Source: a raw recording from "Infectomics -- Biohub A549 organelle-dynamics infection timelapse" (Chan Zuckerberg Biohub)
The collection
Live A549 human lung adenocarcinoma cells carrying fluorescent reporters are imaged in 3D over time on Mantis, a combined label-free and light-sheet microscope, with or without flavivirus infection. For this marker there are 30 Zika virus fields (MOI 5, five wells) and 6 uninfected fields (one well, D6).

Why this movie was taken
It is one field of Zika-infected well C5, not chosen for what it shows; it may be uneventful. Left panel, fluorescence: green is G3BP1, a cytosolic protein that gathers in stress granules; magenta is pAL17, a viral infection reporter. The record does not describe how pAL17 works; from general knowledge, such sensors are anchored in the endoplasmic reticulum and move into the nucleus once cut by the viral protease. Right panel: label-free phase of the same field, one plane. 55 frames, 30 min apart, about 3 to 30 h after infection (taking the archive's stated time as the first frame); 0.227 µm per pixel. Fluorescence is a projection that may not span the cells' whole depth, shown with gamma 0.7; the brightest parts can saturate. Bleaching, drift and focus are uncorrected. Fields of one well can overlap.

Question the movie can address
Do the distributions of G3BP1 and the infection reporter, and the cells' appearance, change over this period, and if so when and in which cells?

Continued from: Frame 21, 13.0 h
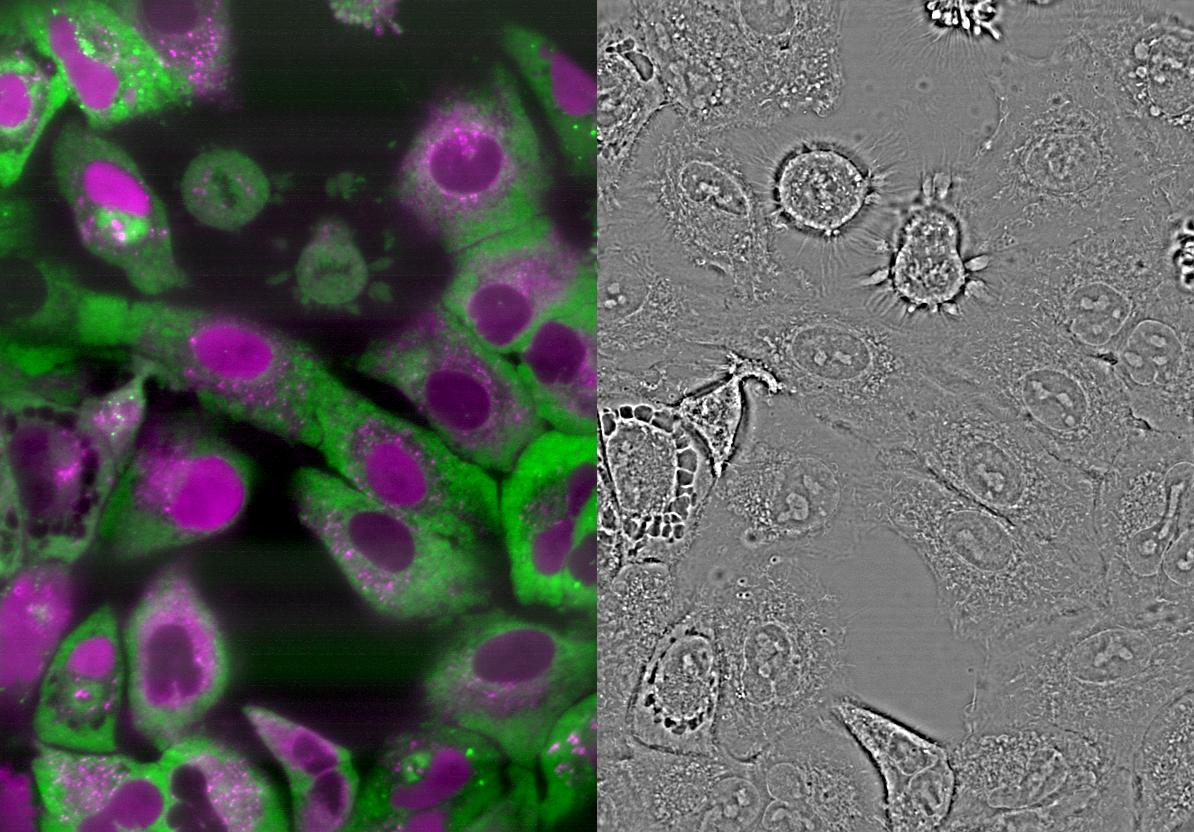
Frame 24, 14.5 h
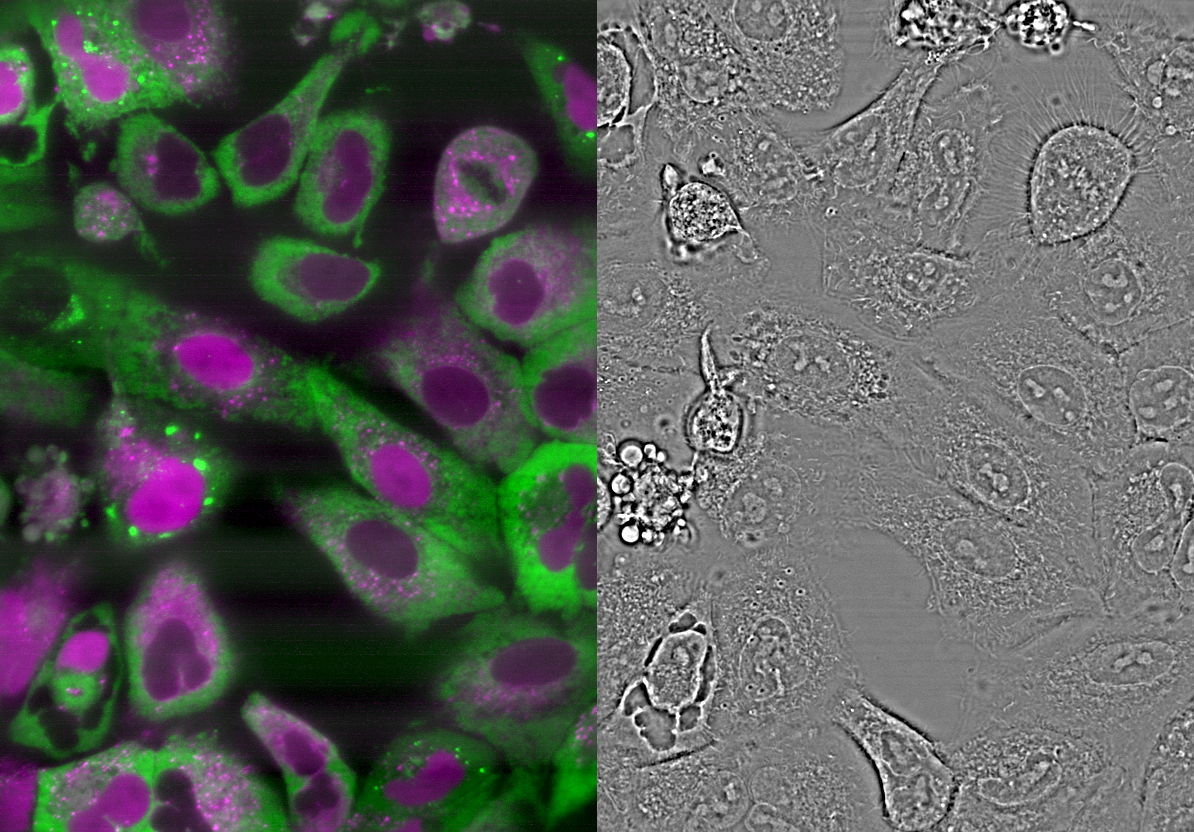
Cells whose pAL17 reads out are following a recurring course: nuclear pAL17 first, then G3BP1 condensation, then often death. The pair's surviving right member, pAL17-rich in its nucleus for hours, formed bright G3BP1 foci by 14.0 h that became fewer and larger by 14.5 h, supporting the delay between protease activity and the stress response. A left-side cell also formed foci at 14.0 h, which gathered beside its nucleus, but it carries almost no pAL17 anywhere, so its dark nucleus says nothing about cleavage and cannot test the order.

The upper-left cell with large G3BP1 bodies blebbed abruptly by 13.5 h, losing its nuclear pAL17 pool, and became a compact remnant by 14.5 h, probably apoptotic. The ring-vacuolated edge cell also broke into blebs by 13.5 h, so its vacuoles preceded death. In the spindle-shaped cell, vacuoles become fewer and larger, probably by fusion, while nuclear pAL17 persists.

Cells with weak nuclear pAL17 still cycle: both mitotic cells yielded two daughters by 13.5 h, without granules, and an upper-right neighbour reached apparent metaphase by 14.5 h.

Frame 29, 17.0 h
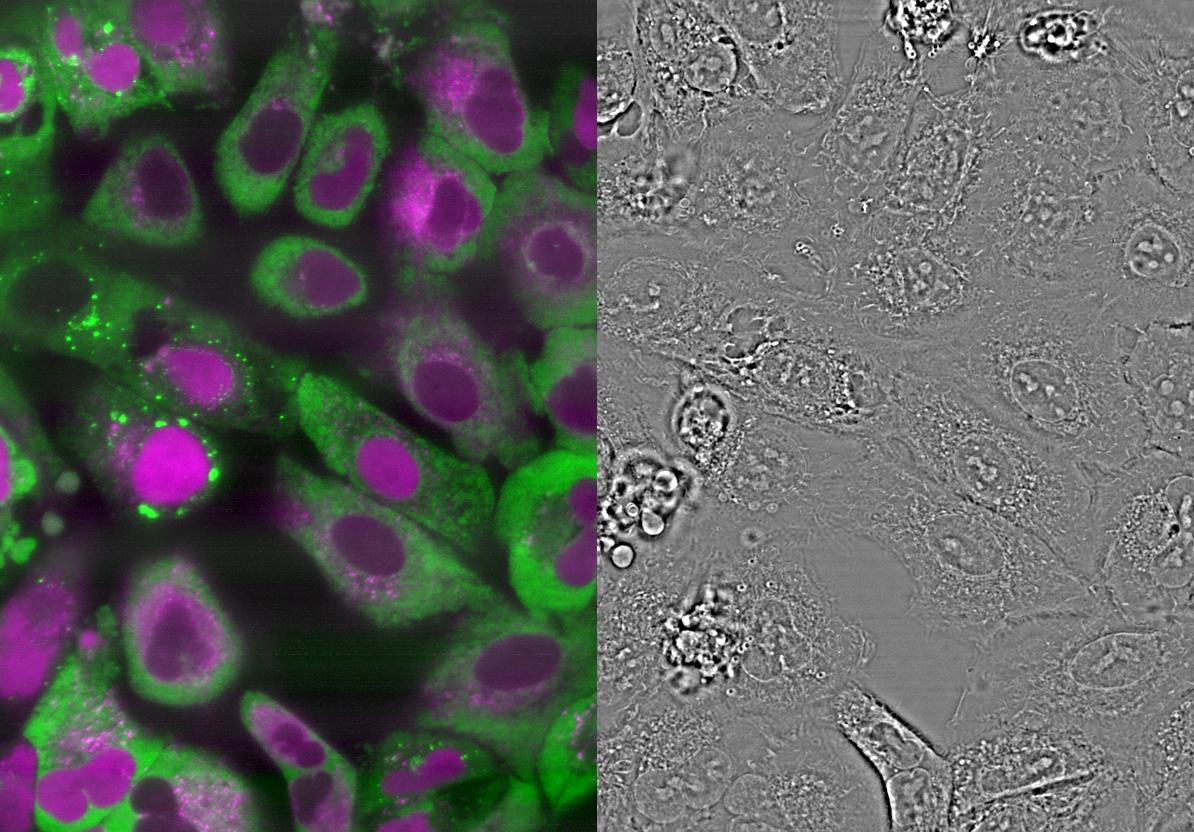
Protease-positive cells keep failing, but vacuolation and G3BP1 condensation can come in either order. In the pAL17-rich cell left of centre, vacuoles opened along the edge from 15.0 h; small G3BP1 foci became evident only around 16.0–16.5 h, then multiplied. The vacuolated spindle-shaped cell died without a clear scattered-granule phase: its vacuoles shrank by 15.5 h, then it broke into granular debris and lost its nuclear pAL17 by 16.0 h. This qualifies my nuclear pAL17–granules–death sequence, since visible granules are not a required step. Vacuoles probably reflect separate membrane or osmotic damage.

The pair's surviving member retains large G3BP1 bodies around its pAL17-bright nucleus while its cytoplasmic signal stays low, suggesting a sustained translational stall. A left-edge cell sheds G3BP1-rich blebs by 17.0 h, probably dying.

The upper-right metaphase cell produced two daughters by 15.0 h. They spread without granules, and pAL17 concentrates beside their dimmer nuclei, so cleavage is not evident there.

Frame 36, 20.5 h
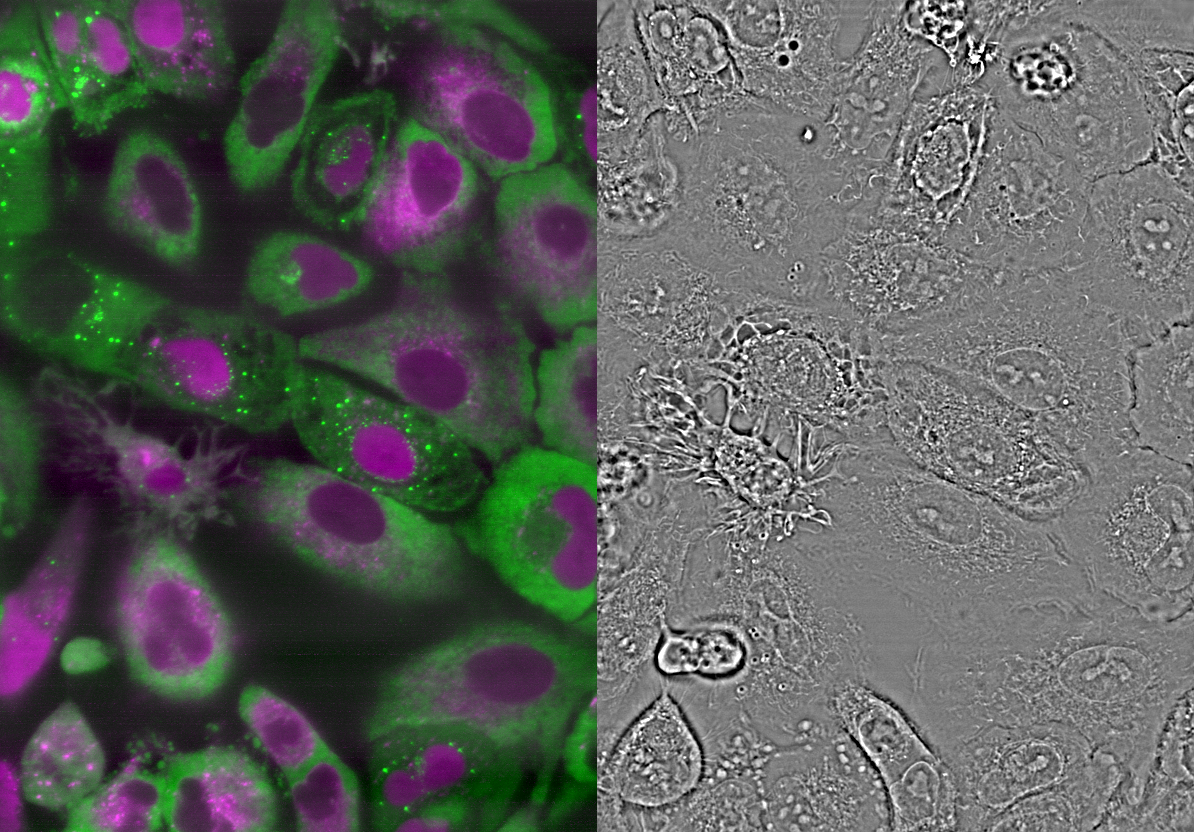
Stress and death spread among cells with nuclear pAL17, now including both daughters of one division. The pair's surviving member kept its large G3BP1 bodies and bright nuclear pAL17 until 19.0 h. By 19.5 h it had shrunk and lost most nuclear signal, and by 20.0 h it was a remnant on spiky retraction fibres. Its last G3BP1 foci then vanished as both reporters dimmed, suggesting leakage or degradation rather than recovery of translation.

The elongated cell right of centre, its nucleus already pAL17-rich, condensed G3BP1 at 17.5 h; foci then enlarged as cytosolic signal fell. The two cells above centre, probably sisters from one of the 13.0 h mitoses, diverge. The small lower one formed several foci at 18.5 h, which dwindled to a patch beside its nucleus by 20.5 h. The upper one instead developed clear zones from 18.0 h and lost diffuse G3BP1 by 19.0 h, with small foci only by 20.5 h and nuclear pAL17 holding steady, so damage can precede condensation.

The two upper-right daughters keep dim nuclei beside a strong perinuclear pAL17 pool, so cleavage remains unproven there.

Two lower-left cells entered mitosis. A lobed-nucleus cell with pAL17-filled nuclei lost its nuclear boundary and rounded up from 20.0 h. Its neighbour with dim nuclei rounded on retraction fibres at 20.0 h and was two daughters by 20.5 h.

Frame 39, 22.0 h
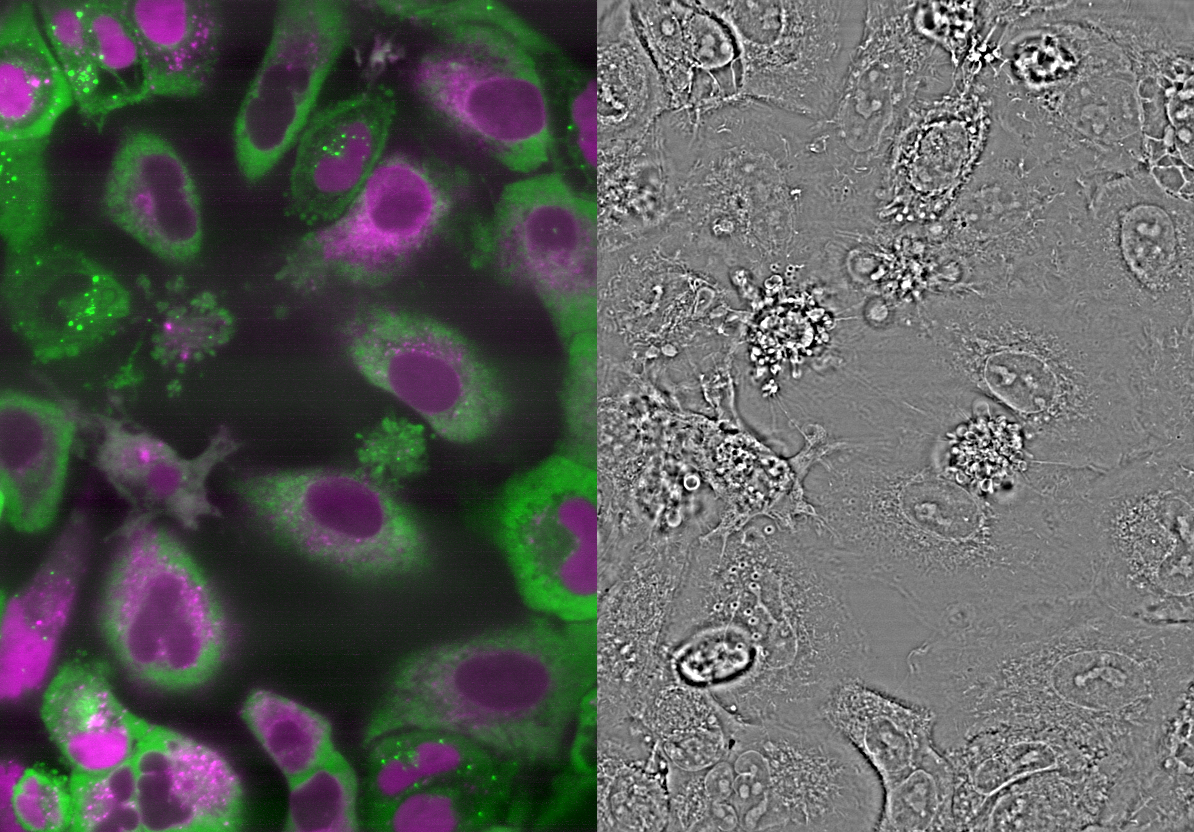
Death now catches up with the stressed cells. The small cell above centre, whose several foci had dwindled to one patch beside its nucleus, blebbed by 21.0 h. By 21.5 h two granule-bearing neighbours had collapsed into clusters of blebs: the cell left of centre and the elongated cell right of centre. These two lost their bright nuclear pAL17 within half an hour, consistent with rapid apoptosis after hours of stress, although blebbing alone does not identify the death pathway. Nearby cells with dimmer nuclear pAL17 and diffuse G3BP1 survive. The upper vacuolated cell also persists, with fewer, larger foci.

The lower-left cell with pAL17-filled nuclei came through mitosis. A small G3BP1-excluding nucleus reappeared by 21.0 h, and by 21.5 h the cell was spreading beside a compact sister whose nucleus also holds pAL17. Its nuclei had been bright for hours before division, the pool mixed into the cell while the envelope was open, and the re-formed nucleus filled again within about half an hour. That fits already cleaved, soluble reporter being re-imported. If so, protease activity prevented neither entry into nor exit from mitosis.

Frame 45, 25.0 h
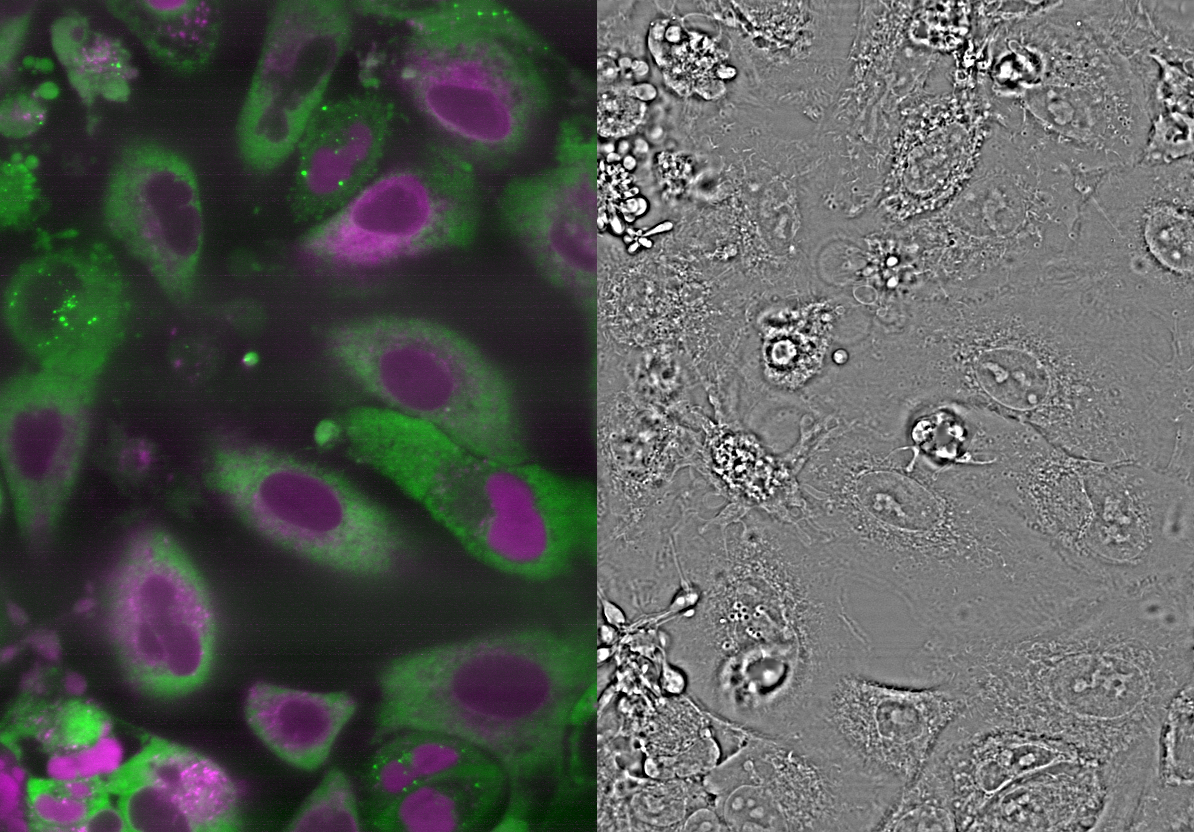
Death continues among the cells with pAL17-rich nuclei, by more than one route. The top-left granule-bearing group starts blebbing by 23.0 h, and blebs cover that corner by 24.0 h. Just below it, a left-edge cell with little pAL17 that had carried G3BP1 foci for hours breaks into blebs by 25.0 h. The vacuolated cell at the upper-right edge shrinks into a refractile remnant. A lower-left cell with little G3BP1 and only tiny foci contracts at 23.5 h and fragments by 24.0 h, so large condensates are again not required.

The dead cell left of centre gathered its blebs into a rounded, vacuolated body by 22.5 h, then lost almost all signal from both reporters between 24.5 and 25.0 h, probably as its membrane ruptured (secondary necrosis).

A right-side cell with bright nuclear pAL17 and diffuse G3BP1 extends into the central gap from 23.0 h, so protease-positive cells can stay motile without granules. The two upper-right daughters still hold pAL17 around dimmer nuclei ten hours after their division, with no granules.

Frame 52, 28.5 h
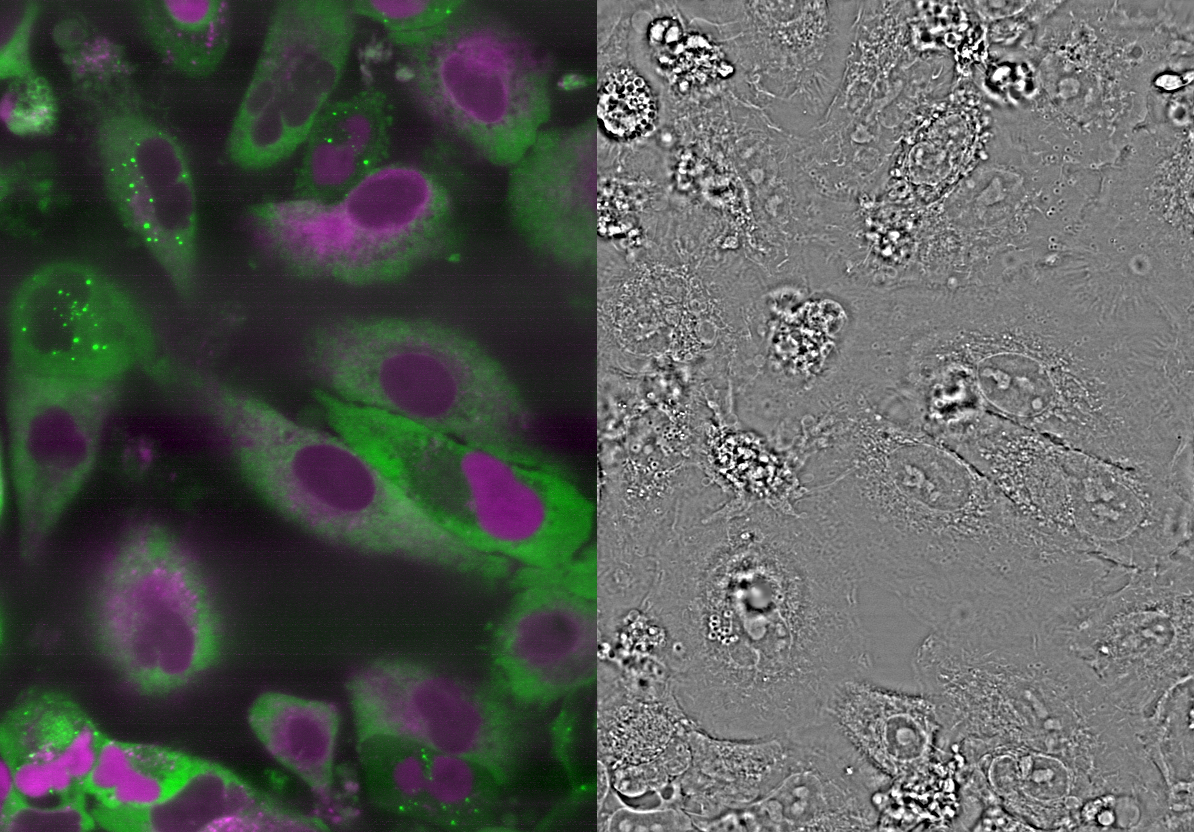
Proliferation, G3BP1 condensation and death still coexist late in this infected field. A large lower-right cell rounds into mitosis by 26.0 h, with G3BP1 entering its former nuclear area. By 26.5 h two daughters have G3BP1-excluding nuclei and no granules.

A lobed-nucleus cell at upper left, probably born in one of the 13.0 h mitoses, condenses G3BP1 between 26.5 and 27.0 h. Foci persist along its nucleus through 28.5 h, although its nuclear pAL17 is dim inside a visible perinuclear rim, so here condensation came without strong nuclear reporter. The response can also be fleeting: a cell at the right edge held about 14 foci at 27.0 h and none half an hour before or after. The granule-bearing cell below the lobed one, which has almost no pAL17 to report with, keeps its foci, suggesting a stress state lasting hours without immediate death. A small cell at the bottom breaks into refractile blebs by 27.5 h, probably dying.

The lower-right cell with foci and two pAL17-bright nuclei survives while that nuclear signal fades; reporter loss or dilution, or a focus change, could explain this, so fading alone does not signal death. The right-side cell keeps bright nuclear pAL17 and diffuse G3BP1, so protease-positive cells still differ widely in timing.

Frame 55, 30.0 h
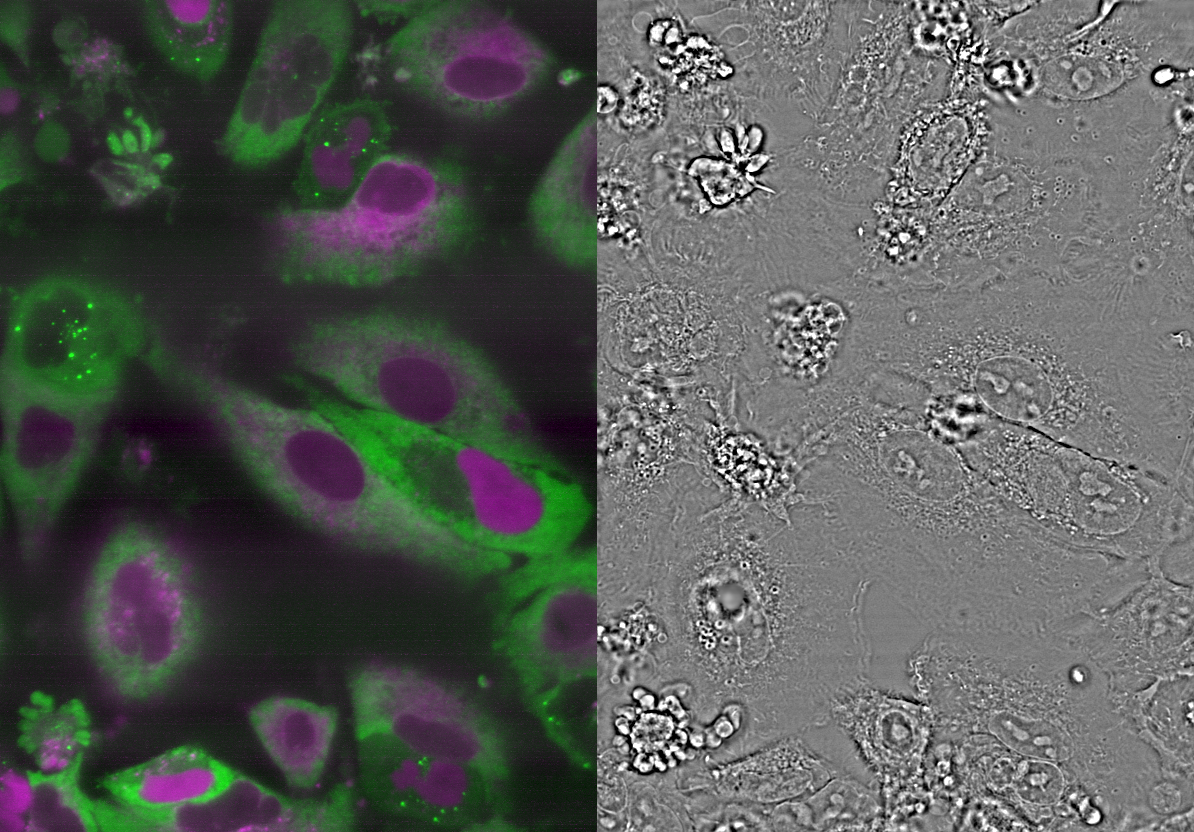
Two granule-bearing cells die as the recording ends, one without any sign of nuclear pAL17 build-up. The lobed-nucleus cell at upper left, its pAL17 weak and still around a dim nucleus, had G3BP1 foci and a spread body at 29.0 h. By 29.5 h it had contracted into a spiky remnant, and by 30.0 h it pushed out petal-like, G3BP1-filled blebs. This fits actomyosin contraction followed by apoptotic blebbing, though the death pathway is untested.

The lower-left cell with a bright pAL17 nucleus, a product of the mitosis that began near 20 h, first lost most of its foci as cytosolic G3BP1 brightened by 29.5 h, then blebbed and lost its nuclear pool by 30.0 h. Contraction thickening the cytoplasm, or granule dissolution, could explain the brightening; either way, fewer foci need not mean recovery. A neighbour with a bright pAL17 nucleus, probably its sister, is still spread.

The left-side cell, which has almost no pAL17, and the lower-right cell with two nuclei keep their foci, and the right-side cell keeps bright nuclear pAL17 with diffuse G3BP1. Outcomes therefore remain asynchronous at 30 h. Uninfected cells in this experiment stayed spread, kept dividing and hardly blebbed, so most of this death probably follows infection, by a route the movie does not reveal.

